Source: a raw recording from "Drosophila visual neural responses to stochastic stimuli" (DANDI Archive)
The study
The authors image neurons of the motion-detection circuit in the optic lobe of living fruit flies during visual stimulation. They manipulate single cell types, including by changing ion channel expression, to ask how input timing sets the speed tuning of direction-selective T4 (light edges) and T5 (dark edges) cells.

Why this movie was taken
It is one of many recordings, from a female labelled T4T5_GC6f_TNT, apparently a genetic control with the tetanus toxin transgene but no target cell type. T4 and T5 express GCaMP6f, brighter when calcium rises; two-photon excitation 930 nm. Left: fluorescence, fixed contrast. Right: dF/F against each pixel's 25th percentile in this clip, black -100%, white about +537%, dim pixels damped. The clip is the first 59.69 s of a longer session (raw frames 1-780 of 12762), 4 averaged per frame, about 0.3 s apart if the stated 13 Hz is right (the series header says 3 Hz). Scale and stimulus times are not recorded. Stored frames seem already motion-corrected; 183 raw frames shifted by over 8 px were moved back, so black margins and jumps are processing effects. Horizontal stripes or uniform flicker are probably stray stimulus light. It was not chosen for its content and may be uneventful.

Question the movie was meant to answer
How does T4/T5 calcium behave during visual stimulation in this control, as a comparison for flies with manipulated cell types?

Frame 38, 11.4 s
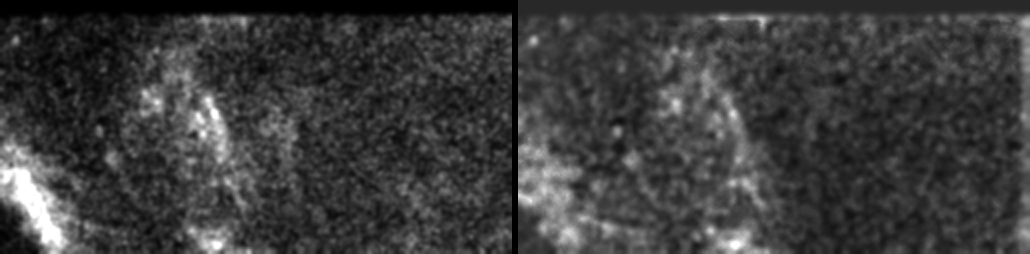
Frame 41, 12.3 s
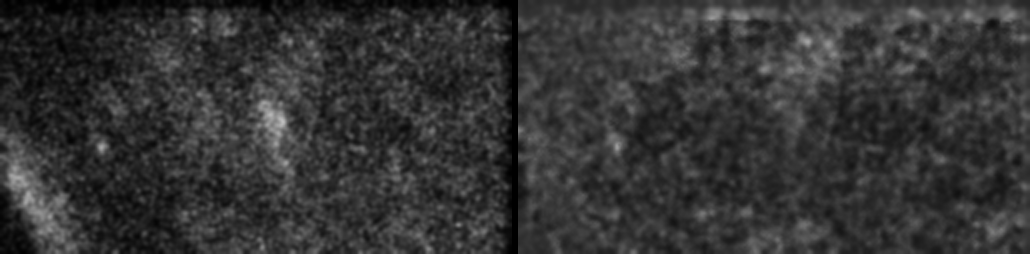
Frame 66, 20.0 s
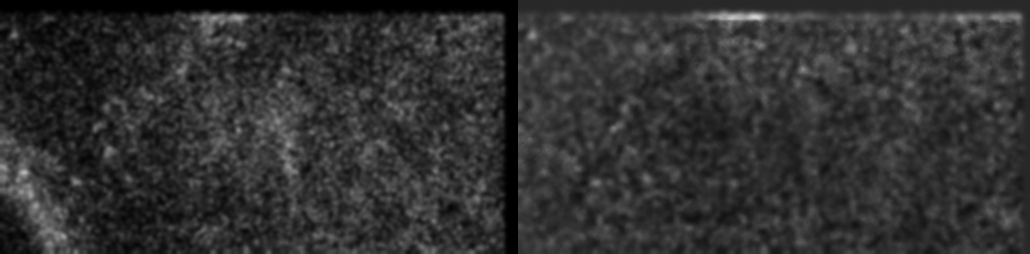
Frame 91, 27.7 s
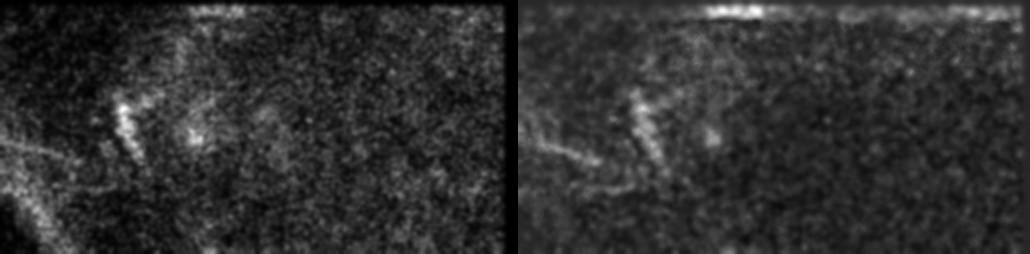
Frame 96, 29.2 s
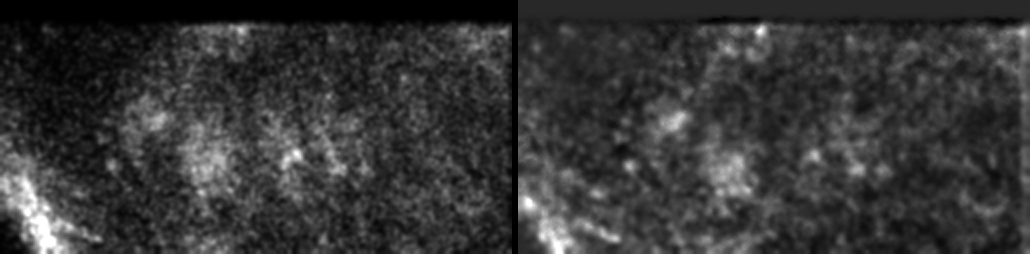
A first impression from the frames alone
The corner mass looks selective for edge polarity but not direction, whereas the central processes differ by direction. Seen: the mass brightens at 11.1-11.7 and 35.7-36.0 s, with probable bright edges moving opposite ways, and again at 59.7 s. It stays near baseline in the probable dark-edge waves at 23.1-25 and 46.8-48.3 s. Opposite waves light largely different central processes. Established: T4 dendrites lie in the innermost medulla and T5 dendrites in the lobula, while axons are sorted by preferred direction in the lobula plate. Inference: one plane may hold a T4 dendritic band containing all direction subtypes together with direction-sorted axons, so input-side and output-side calcium could be compared in one fly. The mass also brightens at 28.9-30.5 and 53.5-54.2 s during depth changes, which weakens the case.

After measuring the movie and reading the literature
Corner strip prefers bright edges, moving either way
A bright strip at the corner of the picture lights up when a bright edge crosses the fly's view in either of two opposite directions and much less, or not at all, for dark edges, while the centre uses different patches for the two directions, as the known wiring of the fly's motion-detecting cells predicts.

T4 cells gather input in the innermost medulla, where all four direction subtypes share columns, and send axons to lobula plate layers sorted by direction (established). A plane cutting both should show a strip answering bright edges whichever way they move, beside a region where opposite directions light different places.

What cannot be tested comes first. There is no neuropil marker or stimulus log, each edge passes once, and only one axis of motion is shown. Averaging and smoothing may blur neighbouring dendrites of different tuning, so a balanced strip does not mean untuned dendrites.

The observation holds in this fly: the corner mass rose in two of two complete bright passages (266 and 208 raw units) and in neither dark one (8 and -4; largest quiet excursion 36), whatever the exact outline. The centre responded modestly to the dark edges. Image shift does not explain the decay at frames 117-122 or the first peak, though a registration jump hides the second onset. Polarity is inferred from stray light; one patch supports it, a second does not in this movie, while all five others show the step.

The full pattern, meaning bright preference with a working dark control and a direction-sorted centre, appears in three of six movies: this one and two others. Bright preference alone appears in five of six, but one of those has no dark response anywhere and another has an uncertain band. The sixth, with a moving sliver, goes against it. Centre sorting is reversed in one movie and undecided in two. 'Selective' is also too strong: in one of the three, the strip gives about a quarter-size response to the first dark edge. In another, the two bright directions differ twofold.

The best single piece of evidence is one fly with a long strip. Bright activity runs down six segments in the first passage and up them in the second, at nearly equal strength. That is a retinotopic sheet mixing directions at this resolution.

I judge the mass to be the T4 dendritic layer and the centre the lobula plate (82%). Response, timing and reversal are seen; names and the mixing of subtypes are inferred.

The mass is also active in two dark-screen periods in this fly only. The second is not a simple shift; depth change and movement-linked activity remain open.

The source paper could not be read. The nearest work opened, a review, already states the polarity split and direction layers. The result is sound but ordinary, useful as a note that some of the archive's planes probably include T4 dendrites beside terminals.

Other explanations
1. Movement in depth brings brighter tissue into the mass. For: registration jumps near 28-35 s and 53.8 s, one of them cutting the onset of the second bright passage. Against: the decay at frames 117-122 occurs with steady margins, landmarks are kept at frames 37-39, and other flies respond at similar stimulus times. About 5% for the edge responses; about 35% for the 28 s event.
2. Stray stimulus light. For: a dim patch rises in bright phases. Against: that rise is about 18 raw units and sustained; the mass rises by over 200 and decays within about a second. About 2%.
3. Lobula with T5 dendrites. Against: it should prefer dark edges; the reverse is seen. Depends on the inferred polarity. About 4%.
4. T4 axon tracts, a single-direction T4 compartment, or mixed T4 dendrites and tract. For: thin lit processes join strip and centre; unequal directions in rec_15982633. Against: sheet-like wave reversal and balance in rec_15983215. About 7%.
Dark-screen activity: movement-linked activity, residual depth change or an unresolved stimulus are all open. The 52 s event keeps a 0.93-0.96 match, so it is not merely a lateral shift.

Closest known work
NEAREST: PMC7069908 (review; opened, passages). It summarises Maisak 2013: T4 answers ON edges with little or no OFF response, T5 the reverse, and each lobula plate layer carries one direction. Same: polarity split and direction sorting. Differs: the passages read do not show a mixed T4 dendritic band beside sorted terminals in one plane. All that is left as new is that note about this archive's imaging planes, and the unexplained dark-screen activity in one fly.
PMC5582866 (opened, passages): T4 dendrites in proximal medulla, four subtypes per column, axons sorted by direction; recordings in lobula plate.
PMC4978522 (opened, passages): Figure 1b caption describes dendrite bands and four terminal layers; recordings in layer 3.
PMC12488493 (opened, passages): EM of T4 dendrites in M10 as a retinotopic map; anatomy only.
PMC13211874 (opened, passages): C2/C3 are ON-selective and non-directional, a similar aggregate signature in other cells; also T4/T5 GCaMP6f recordings.
PMC5047565 (opening only): direction layers imaged in terminals.
Maisak 2013 itself was not opened.

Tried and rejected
MEASUREMENTS AGAINST THE READING, all reported:
- rec_15983215 mass responds to dark edge 1, +84 v quiet maximum 22, in all six segments (+56 to +110); dark edge 2 is borderline (+24). rec_15983291: dark +16 and +12 v quiet maximum 11. rec_15982633: eroded ROI +31 v 27.
- rec_15982958: dark 80 and 140 equal or exceed bright 2 (85), quiet maximum 80; moving sliver.
- rec_15982633: at stricter visibility the full corner ROI loses bright passage 1 (+4), because the ROI is partly off-frame; the eroded ROI keeps it (386). Directions unequal.
- Centre sorting absent in rec_15983291 (B1-B2 r 0.64 v same-direction 0.27 and 0.34), undecided in rec_15982958 (0.38 v 0.55 and 0.39, P = 0.23), and confused in rec_15982260 (B1-D1 -0.08; opposite pair B2-D1 0.33 as large as B2-D2 0.32). No layer borders were traced.
- Second stray-light test fails in the main movie.
- Wave order inside the main movie's mass is unresolved: segments peak in one frame.
REJECTED: lateral shift and stray light as the cause of the bright peaks; insensitivity of the measure in main, rec_15982633 and rec_15983215.
DATA HANDLING: 4-frame averaging, smoothing and registration cannot create bright-only peaks recurring across flies, but they can blur unlike directions together in the mass, so they could contribute to its apparent lack of direction tuning. Registration hides the second passage's onset. The 60 s excerpt gives one passage per edge type and cuts off at the third bright edge. The displayed dF/F panel was not used.

